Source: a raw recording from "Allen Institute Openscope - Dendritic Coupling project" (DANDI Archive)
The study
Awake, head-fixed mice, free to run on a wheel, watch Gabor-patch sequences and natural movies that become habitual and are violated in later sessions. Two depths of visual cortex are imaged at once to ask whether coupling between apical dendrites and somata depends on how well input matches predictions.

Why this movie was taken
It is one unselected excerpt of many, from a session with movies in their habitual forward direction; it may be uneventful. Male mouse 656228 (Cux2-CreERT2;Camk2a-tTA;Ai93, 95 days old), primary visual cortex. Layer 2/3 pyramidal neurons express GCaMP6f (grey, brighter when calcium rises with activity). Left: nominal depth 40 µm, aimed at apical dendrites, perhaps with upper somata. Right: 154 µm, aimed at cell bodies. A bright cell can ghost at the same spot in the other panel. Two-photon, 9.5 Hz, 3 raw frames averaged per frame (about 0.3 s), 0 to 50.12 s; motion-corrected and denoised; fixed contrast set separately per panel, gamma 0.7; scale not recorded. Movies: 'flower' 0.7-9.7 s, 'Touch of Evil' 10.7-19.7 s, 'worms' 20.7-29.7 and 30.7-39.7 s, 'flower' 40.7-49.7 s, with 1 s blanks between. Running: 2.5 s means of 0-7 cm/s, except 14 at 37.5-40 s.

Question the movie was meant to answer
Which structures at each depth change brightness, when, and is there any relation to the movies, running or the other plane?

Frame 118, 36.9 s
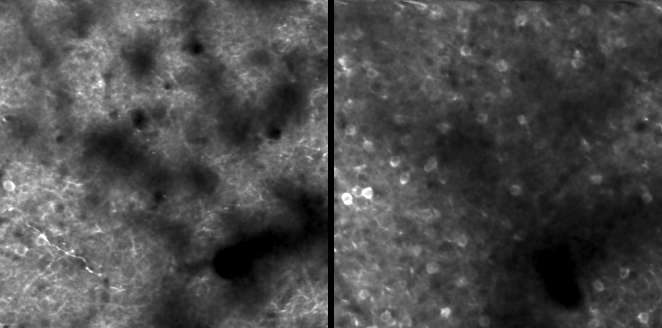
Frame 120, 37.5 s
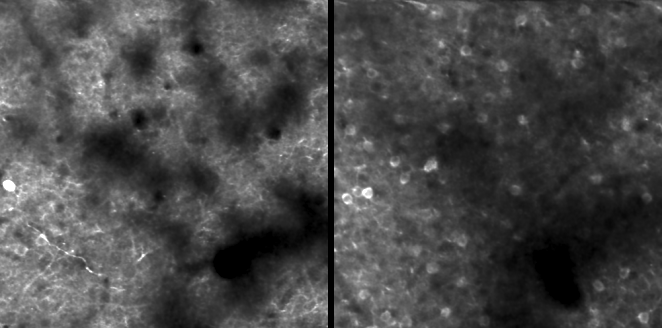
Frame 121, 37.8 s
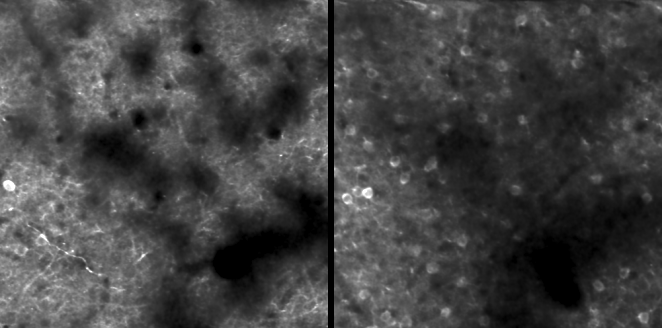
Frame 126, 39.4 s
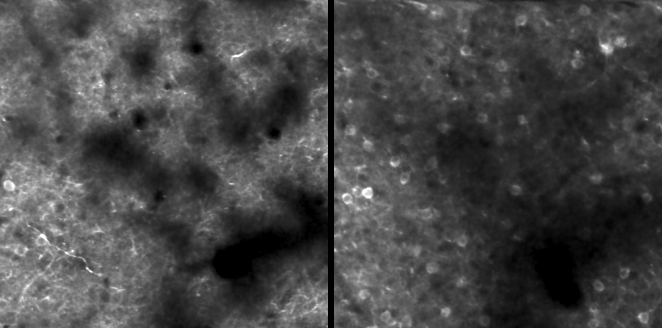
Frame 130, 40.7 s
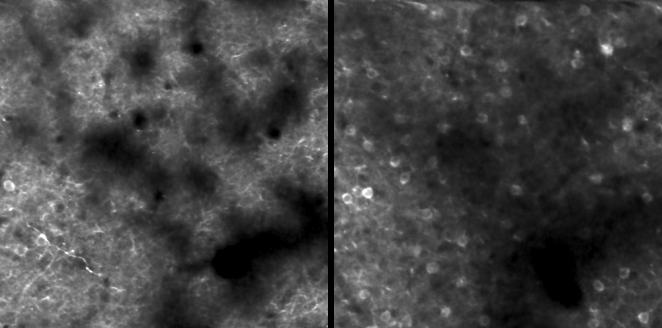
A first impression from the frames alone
Probable soma and tuft of one layer 2/3 cell, with the tuft signal ending first. Seen: the deep soma and the superficial process rise together at 39.1-39.4 s and stay bright at 40.0 s. By 40.7 s the process is faint while the soma is still bright. The deep cell's own thin process also fades before its soma. The lateral offset and different shape argue against a ghost. Earlier notes report the same pairing in two other recordings, with one of them also containing somatic firing and little process signal. Inference: this may be one cell whose tuft is sometimes engaged and sometimes not, which is the coupling the project wants to measure. Faster clearance in thin processes (established) could explain the earlier fall.

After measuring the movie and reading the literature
One deep cell and its likely surface dendrite
A deep nerve cell and a short branch above and to one side of it lit up together in 3 of 6 firings of that cell, one in each of three recordings of the same patch of mouse visual cortex up to two weeks apart, so the two are very probably parts of one cell whose branch does not always join in.

A deep cell body and a short superficial process about 35 pixels to one side brighten together from 39.1 s; the process is faint by 40.7 s while the soma stays bright. The reader's timing is right, and the soma's own lower dendrite also fades early. Saturation does not create the order, and a ghost would be displaced about 5 pixels, not 35.

No z-stack exists, so the connection is inferred. One clip cannot establish the pair: chance tests were mixed, and another deep cell correlated 0.82 with the process. Two further movies of the same mouse register on the same field. With outlines carried over unchanged, the process joins 3 of 6 somatic events, one per recording, over 14 days. In both independent recordings the correlation beats every one of 137 time shifts. Among 36 active deep cells this soma is the process's best match in 3 of 3 recordings, and its repeating partner score of 0.65 exceeds the next cell's 0.47 and the shuffle maximum of 0.39. I put one cell at 0.92.

The process was undetected in the other 3 events. Only one is a strong dissociation: in the reversed-movie session, a somatic event of 110 raw units gave no process signal (z -1.3), while one of 72 gave a clear one (z 7.8). The coupled event lasted longer. Longer bursts reaching the tuft is the simplest account, untested; axial movement is not excluded. Against a strictly soma-led tuft, a small process-shaped bump at 36.9 s came with almost no somatic rise. Its cause is unresolved. Three other process-only bumps were a neighbouring spot (two) or diffuse (one).

Processing could matter. The movies are denoised, averaged over three raw frames, shrunk and excerpted. Averaging limits timing to about 0.3 s, and denoising may alter weak signals, so the missing and weak events are less secure than the strong ones. Neither readily makes a curved structure 35 pixels away recur with one soma in three recordings. Excerpting limits the sample to six events in 150 s.

Nearest known work is PMC6821494, where L2/3 dendritic transients mostly coincide with global events, and PMC6974354, where about 40 % of layer 5 somatic events fade before the tuft. What is left as new is one probable V1 layer 2/3 soma-tuft pair, recovered from two planes by repetition. I claim nothing about other cells, or about predictions or violations. Full-session traces of this pair, plotting process amplitude against somatic event area, would be the next test.

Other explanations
1. Chance or shared drive near the running bout. Viable from the main clip alone: another deep cell correlates 0.82 with the process there, and deep-superficial coincidences exceed chance at any distance (48 against 25). Against: the pair repeats in 2 further recordings and the shift tests. In rec_15984904 running was near 0 at the joint event; in rec_15985024 about 7 then 0 cm/s (record). About 0.04.

2. Ghost. Against: 35 px offset, curved shape, separate ghost spot. Below 0.01.

3. A different, similarly driven cell. Cannot be excluded without a z-stack. About 0.03.

4. Missing process signal from axial shift or noise. In-plane shift is 0 and focus correlation 0.961 against 0.959, but an axial move of a thin process is not measured. Expected about 30-40 raw, measured -5 with null sd 4. About 0.25.

5. Earlier fall because tuft activity truly ends first. The soma's own lower dendrite falls equally fast in the main event (1 cell), which favours clearance. About 0.25.

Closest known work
Nearest opened: PMC6821494, motor cortex. L2/3 dendrites imaged with their somata (13 neurons, 6 mice); most dendritic transients coincide with global events, independent ones are rare, and decay differs between soma and dendrite. Same: joint events in L2/3, differing decay. Differs: traced dendrites, other area.

PMC6974354 (opened): V1 layer 5. Almost all tuft events accompany somatic ones, about 40 % of somatic events fade before the tuft, soma kinetics slower. Same: the asymmetry and kinetics. Differs: layer 5, traced.

PMC9233502 (opened): auditory cortex L2/3, tuft branches of traced neurons mostly alike. Differs: learning.

PMC12929537 (opened): human L2/3 slices, spatial profile of spike-evoked calcium. Differs: slice.

PMC10860604 (opened): same programme, not the same cells.

Waters 2003, PMC6740370 (not open; title only): supralinear tuft calcium influx in L2/3, likely the closest mechanism.

Left as new: one probable V1 L2/3 soma-tuft pair identified from two planes by cross-session repetition, followed over 14 days.

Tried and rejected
Measurements against the reading:
- Main clip alone: near-pair shift test 4 against 0.9 (p 0.007) at a low threshold, but p 0.36 and 0.21 at two higher ones.
- Four process-trace peaks above 4 sd have no detected somatic peak. Frames 6 and 37 of the main clip are a separate spot at the outline's tip. Frame 125 of rec_15984904 is diffuse and unresolved. Frame 118 of the main clip (36.9 s) does fill the left two thirds of the process (about 37 raw) with the soma rising only about 13 raw, during a widespread burst of deep-cell activity; this may be a tuft-dominant event or surrounding signal.
- In rec_15984904 f132-134 the right third of the outline stays dark (-0.004 against 0.08-0.09), and 0.3 % of left positions are brighter.
- The process leads by about one frame in the main clip but has zero best lag in the other two.

Stimulus link: not tested, six events.

My first report said both other recordings had little running; that was wrong for rec_15985024 and is corrected.

